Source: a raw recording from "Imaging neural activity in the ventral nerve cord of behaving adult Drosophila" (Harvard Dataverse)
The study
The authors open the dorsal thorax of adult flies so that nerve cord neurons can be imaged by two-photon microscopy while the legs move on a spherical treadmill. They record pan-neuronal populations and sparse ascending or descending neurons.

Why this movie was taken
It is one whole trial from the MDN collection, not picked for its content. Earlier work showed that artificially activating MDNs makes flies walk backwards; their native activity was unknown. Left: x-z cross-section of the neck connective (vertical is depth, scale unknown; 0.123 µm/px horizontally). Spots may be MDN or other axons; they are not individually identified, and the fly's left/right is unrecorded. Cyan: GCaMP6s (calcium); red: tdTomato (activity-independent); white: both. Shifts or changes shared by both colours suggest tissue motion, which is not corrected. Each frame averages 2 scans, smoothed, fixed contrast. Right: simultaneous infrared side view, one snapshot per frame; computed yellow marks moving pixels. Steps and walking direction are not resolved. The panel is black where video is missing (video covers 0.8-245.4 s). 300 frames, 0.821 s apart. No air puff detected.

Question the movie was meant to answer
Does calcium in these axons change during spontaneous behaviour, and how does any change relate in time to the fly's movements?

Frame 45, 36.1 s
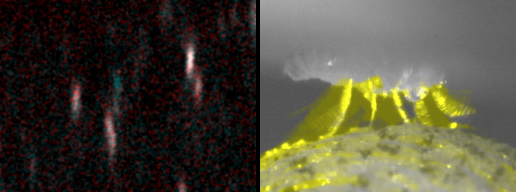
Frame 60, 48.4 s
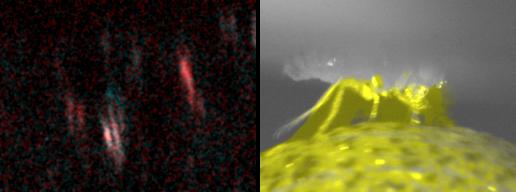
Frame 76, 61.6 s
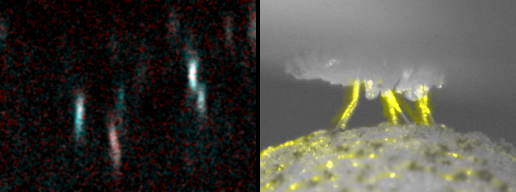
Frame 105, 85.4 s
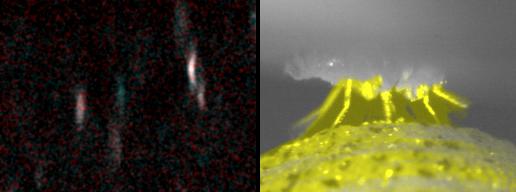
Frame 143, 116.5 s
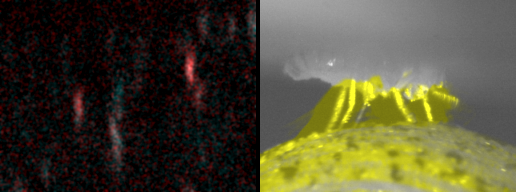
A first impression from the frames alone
Calcium drains slowly during standing but collapses within seconds of walking onset. Seen: from about 73 s GCaMP6s falls with a time constant near 10 s while legs and ball stay still. Walking begins at 84.5 s, calcium is little changed at 85.4 s, and all three axons are fully tdTomato-rich by 90.3-91.1 s, a fall with a time constant of one to two seconds. Known: GCaMP6s decays in roughly a second or more, so the slow phase probably reflects tapering firing and the fast phase near-complete loss of firing. Inference: the walking command or feedback from moving legs actively inhibits these neurons, rather than the neurons simply running down. Only one long stand supports this, and the axons double and dim at 90.3 s.

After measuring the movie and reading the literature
Calcium fall speeds up when walking starts
In one long pause, calcium in neck nerve fibres thought to drive backward walking drained slowly while the fly stood still and then dropped to its floor soon after it began to walk; only 4 of 8 comparable walk starts in this fly showed a clear speeding-up, a second fly showed the opposite, and the cause is untested.

Moonwalker descending neurons make flies walk backwards when stimulated. The question here is how their calcium leaves when a fly goes from standing to walking. Three tests the mechanism needs cannot be run on this movie: voltage recording, passive ball rotation and walking direction. Generality came out against: the only other fly opened shows the reverse.

The first reader saw the event correctly, in one bout. After a burst at about 61 s all three axons stay bright while the fly stands, then GCaMP6s drains with a time constant of roughly 8-13 s. Walking starts at 84.6 s, and the signal reaches its floor by 89-90 s. For the three-axon mean, a switch at about 85.4-86.0 s fits better than one smooth decay through a cooperative indicator; the left axon alone does not distinguish them. The red channel barely changes, and no green pixel clips at the knee. Averaging of two scans blurs timing by about one frame but cannot create the rate change.

Does it repeat? In three movies of this fly, eight walks began with raised calcium. The decline was steeper after onset in 6 of 8, and clearly steeper than at pseudo-onsets inside stands in 4 of 8. The half-fall took between 1.6 and 10.7 s. When movement traces are shifted in time as a control, raised calcium falls faster during movement in 3 of 3 fly-1 movies.

Against: one fall in 1315 began about three seconds before the legs moved; movie 1300 opens with a fast fall on a still ball, and its stationary and moving medians barely differ. In fly 3, fast falls came during front-leg rubbing with the ball still, and raised calcium fell faster off the ball's movement than on it. That fly hardly stood still, so standing was not compared.

Active inhibition is therefore untested, not shown. A time constant near 1.25 s matches GCaMP6s's own off-rate (half-time 1.14 s): firing probably nearly stopped, whether from lost excitation or added inhibition. The simplest account, for fly 1 only, is a tonic drive in stationary and perhaps pushing or backward states that is withdrawn as sustained walking, presumably forward, is established. Mixed backward steps could explain the delays; that is inference.

The nearest paper is the source itself, which analyses rises before backward walking and does not describe falls in its text; Fig. 4c may show them. New, if it holds, is the fall. The deposited ball velocities would allow a direct test across all MDN flies.

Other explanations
1. Active inhibition by a walking command or leg feedback (about 15%). For: knee about 1 s after onset. Against: delays of 1.6-10.7 s; falls of similar speed during front-leg rubbing with the ball still in fly 3 (five clear bouts of seven, e.g. G/R 1.7 to 0.6 over frames 54-62) and with a still ball in fly 1. An off-rate at the indicator's limit cannot distinguish inhibition from lost excitation. Leg feedback alone is further weakened by the 1315 fall that began before movement.
2. One smooth decay made to look two-phased by clipping or a cooperative indicator (about 10%). For: clipping early in the stand; L alone does not favour the switch. Against: mean, B and N do; no green pixel clips at the knee; an unclipped-flank measure agrees.
3. Tissue displacement or defocus (under 5%). Against: tdTomato nearly unchanged across onset.
4. Coincidence of an intrinsic fall with walking in this bout (about 15%). For: 4 of 8 onsets without clear steepening; fast still-ball falls exist. Against: shift test in 3 of 3 fly-1 movies.

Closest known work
Nearest: PMC6197219 (opened): same axons and dataset; reports MDN rises with backward walking. What is left as new is the fall: two rates in one stand, and faster falls during movement in one fly. PMC9605690 (opened at passages): population recording of descending neurons; a small fraction encode resting, backward walking too scarce to analyse; MDNs not singled out in the passages read. PMC10076225 (opened at passages): ascending axons encoding resting and walking; different cells. PMC13001486 (opened at passages, preprint): MDNs fire synchronously through gap junctions; knockdown MDNs have lower resting potential, attributed to coupling with GABAergic cells; no recording at walking onset in those passages. PMC7710706 and PMC11446846 (opened at passages): MDN outputs and halt neurons under stimulation, not native MDN activity. PMC9411199 (opened at passages): MDN stimulation only. PMC6097840 (seen in search only): larval MDNs turn on backward and turn off forward crawling; a lead, not a test.

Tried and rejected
Displacement: tdTomato nearly constant across onset. Saturation as cause of the knee: unclipped flank pixels agree. Two-scan averaging and smoothing: one frame is 0.82 s, so they blur the knee by about a frame and could make it look later or gentler, but cannot turn a 12 s decay into a 1.25 s one. The excerpt itself (frames 90-112) was chosen for the effect; a check tests all 8 onsets to offset that. Hidden leg movement in the slow drain: only tiny counts from frame 85 on, too small to interpret. G/R for the dim central spots unusable because red nears zero. A first fly-3 grooming script failed, redone in a check. Walking direction not recoverable from one snapshot per frame. Searches for MDN silencing or inhibition at walking onset found no direct report.

